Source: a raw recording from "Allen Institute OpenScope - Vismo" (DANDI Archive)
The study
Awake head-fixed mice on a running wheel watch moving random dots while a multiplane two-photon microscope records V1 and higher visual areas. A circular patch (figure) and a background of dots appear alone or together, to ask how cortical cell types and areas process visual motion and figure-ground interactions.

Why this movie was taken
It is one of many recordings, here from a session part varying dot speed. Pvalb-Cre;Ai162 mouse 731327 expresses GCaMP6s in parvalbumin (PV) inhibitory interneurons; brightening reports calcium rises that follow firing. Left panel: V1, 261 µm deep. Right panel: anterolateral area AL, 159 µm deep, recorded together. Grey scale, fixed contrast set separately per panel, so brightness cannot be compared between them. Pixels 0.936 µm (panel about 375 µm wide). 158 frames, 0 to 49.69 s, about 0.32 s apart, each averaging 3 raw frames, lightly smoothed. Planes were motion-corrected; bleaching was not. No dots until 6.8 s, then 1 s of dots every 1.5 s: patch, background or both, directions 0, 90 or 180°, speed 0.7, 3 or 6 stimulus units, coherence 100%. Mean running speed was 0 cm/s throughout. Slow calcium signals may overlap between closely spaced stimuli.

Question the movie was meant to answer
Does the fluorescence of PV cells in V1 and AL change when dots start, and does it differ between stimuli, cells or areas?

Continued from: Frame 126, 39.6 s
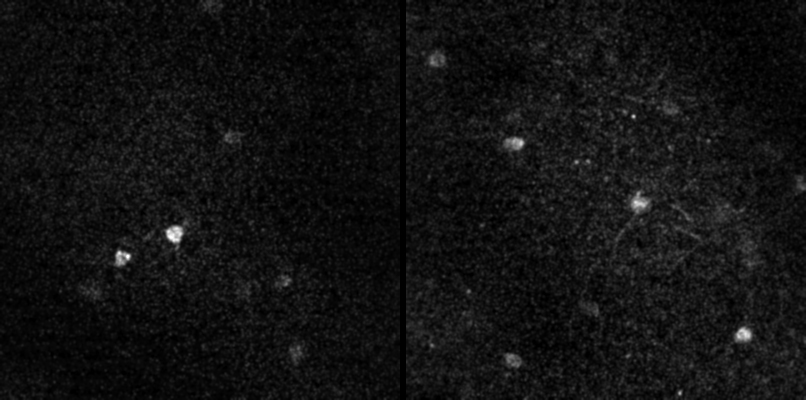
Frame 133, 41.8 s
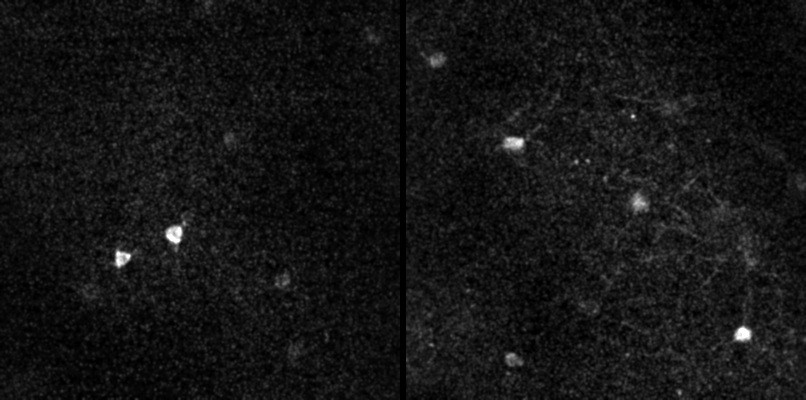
PV cells in both areas probably gain shared excitation from the twenty-third presentation (about 39.8 to 40.8 s, patch and background), a close match to a dot onset. In V1, the soma nearer the middle of the plane is brighter by 40.2 s; its neighbour gains about 50% by 40.5 s. Both stay high, with short processes. In AL, the brightest soma starts to gain at 40.2 s and the upper clear one is clearly up by 40.5 s; by 41.8 s they have gained about 60 and 70%, the brightest near the display ceiling. A burst of spikes, then slow GCaMP6s summation, would fit this climb past dot offset.

The rise is not uniform: AL's lower clear soma barely changes, and the central soma is slightly dimmer and blurred by 41.8 s as its descending process fades and other neurites emerge. A process also appears above the brightest cell as its soma starts to gain, so movement through focus probably contributes, though the two AL cells that rise are nearly 300 µm apart. The twenty-fourth presentation (from about 41.3 s) adds no clear V1 step yet, while both rising AL somata gain further.

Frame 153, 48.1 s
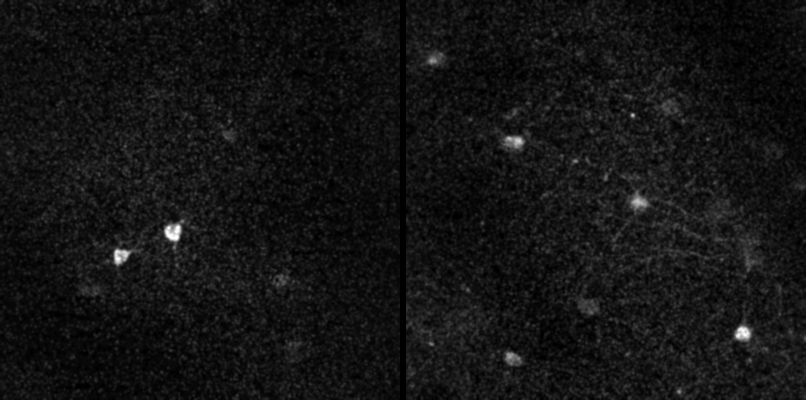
AL's PV cells split into two groups moving in opposite directions. The brightest soma stays evenly filled near the display ceiling through the twenty-fifth presentation (about 42.8 to 43.8 s) and into the twenty-sixth (about 44.3 to 45.3 s), then loses about 30% between 44.9 and 46.8 s. The upper clear soma peaks around 44.0 s and nearly halves by 48.1 s. Weaker shared drive, with clearance outpacing entry despite continuing dots, would explain this. Following the slow background from about 45.8 s, however, the central soma gains about 70% and the lower clear one over 40% by 47.2 s, before both ease. The rise in the second group rules out bleaching as the main cause, and may mean that different inputs drive the two groups. The central cell's descending process and paired neurites sharpen and the ring-like soma brightens with them, so a focus shift probably adds to these gains.

V1's pair also changes more slowly than the dots. Both somata lose about a quarter between 41.8 and 43.7 s, then recover; both are brighter again by 46.5 s, the neighbour nearer the middle of the plane turning from ring-like to filled. Changing drive is likely, with some refocusing and no step at each onset.

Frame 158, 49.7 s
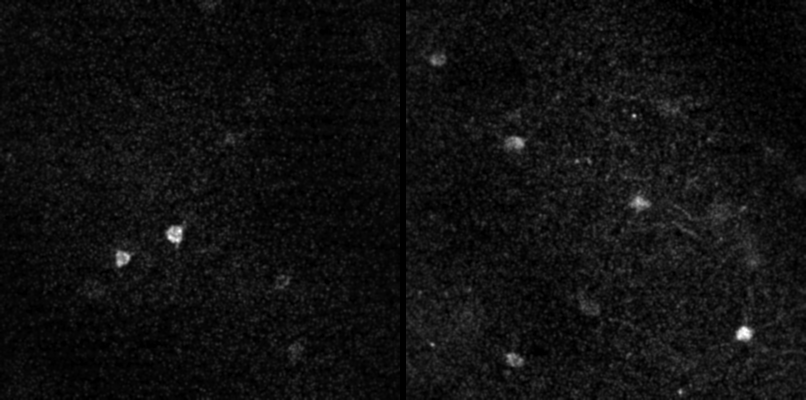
PV cells in both areas lose calcium as the movie ends. V1's two somata are about 15 to 20% dimmer at 49.7 s than at 48.1 s and their short processes have weakened, as expected if clearance outpaces entry through the last presentation (from about 48.8 s), a slow patch alone. The neighbour nearer the middle of the plane is ring-like at 49.1 s and more filled at 49.4 s, so refocusing contributes.

In AL, the upper clear soma loses about a fifth, the brightest holds and the lower one fluctuates without a net change. The central cell dims and its descending process fades by 48.7 s, then its paired neurites sharpen from 49.4 s, again fitting movement through focus.

Across the movie, dot presentation lifts PV calcium well above the pre-dot level: even now both V1 somata are about three times brighter than before 6.8 s. On top of that, signals swing over seconds and differ between cells and areas, without a reliable step at each onset. Somata tend to gain when the dots include the background and to fade when a patch appears alone, but few presentations, slow GCaMP6s and brain movement leave finer selectivity unresolved.

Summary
PV interneurons pool excitation from nearby pyramidal cells, and in V1 also from thalamus, and return fast inhibition. GCaMP6s turns their spikes into calcium signals lasting seconds. Before dots, both V1 somata and two AL somata dimmed (0 to 6.3 s). The first dots, a slow patch, lifted the V1 cells from 7.0 s; AL joined from 8.2 to 8.9 s, around the onset of a fast full background, until every clear AL soma had about doubled by 10 to 12 s. The V1 pair then averaged about four times its pre-dot level and never returned to it. On this raised level the signals swung over seconds: AL eased by 13.9 s, and V1 fell at 18.0 to 20.3 s despite continuing dots. Both areas rose again at 22.5 to 27 s, sagged during lone patches (30.8 to 33.5 s), and gained again around 38.6 s and 40.2 to 41.8 s. Changing drive and slow clearance probably shaped these swings. Both planes slipped together by up to about 2 µm, so movement, which also changed which neurites were in focus, contributed too.

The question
PV fluorescence does change when dots start: V1 first (7.3 s), AL about a second later, and it stays raised. V1 and AL joined at different stimuli, so this delay may be a stimulus preference rather than a relay. Single later onsets often give no clear step. Stimuli do differ. After the first presentation, somata on average gained during the 21 presentations containing the background and faded during the 7 lone patches, in both the V1 pair and AL. In two other recordings of the same AL cells from this mouse, the upper clear soma also faded after lone patches. A small patch probably misses or weakly drives these cells' receptive fields. The comparison is modest, since presentations follow one another within the calcium decay. Direction and speed cannot be judged, although a fast background coincided with two of the clearest joint rises (8.3 and 24.8 s). Cell-free dark areas also brightened and dimmed within about one frame of background dots, probably stray screen light, so the diffuse pulses at those presentations are not counted as PV activity. Cells differ: AL's lower soma doubled early, then stayed low except near 47 s, while the brightest and upper cells kept swinging. Few cells and different depths prevent a general comparison of areas.

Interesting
1. V1's two PV neighbours, about 50 µm apart, vary together (correlation about 0.7 after 10 s) but sometimes separate (37.7 s). AL's brightest and upper somata covary as strongly at nearly 300 µm. Shared input could explain both; electrical coupling, known between PV cells elsewhere, could add only to the close pair. Confidence is moderate for covariation, low for mechanism. Compare pair correlations with distance after motion correction, then test coupling with paired recordings.

2. Lone patches let PV calcium sag in both areas (17.3, 30.8 to 33.3 and 35.3 to 37.7 s), and AL cells recover when the background returns (18.8, 33.8, 38.3 s). PV cells may need the larger stimulus. Confidence is moderate. Map each cell's receptive field, then present patches of several sizes inside it with long gaps.

3. AL's central cell repeatedly shows and loses its arbor (8.5, 20.9, 34.5, 47.2 s) without running. Some neurites sharpen and fade within a second, and at 20.9 s both planes shift together, so depth movement is likely; at 8.5 s the somata brighten at the same time, so calcium probably helped. Image a calcium-insensitive marker in volumes alongside body video; neurites that brighten in a stable volume would indicate dendritic calcium.

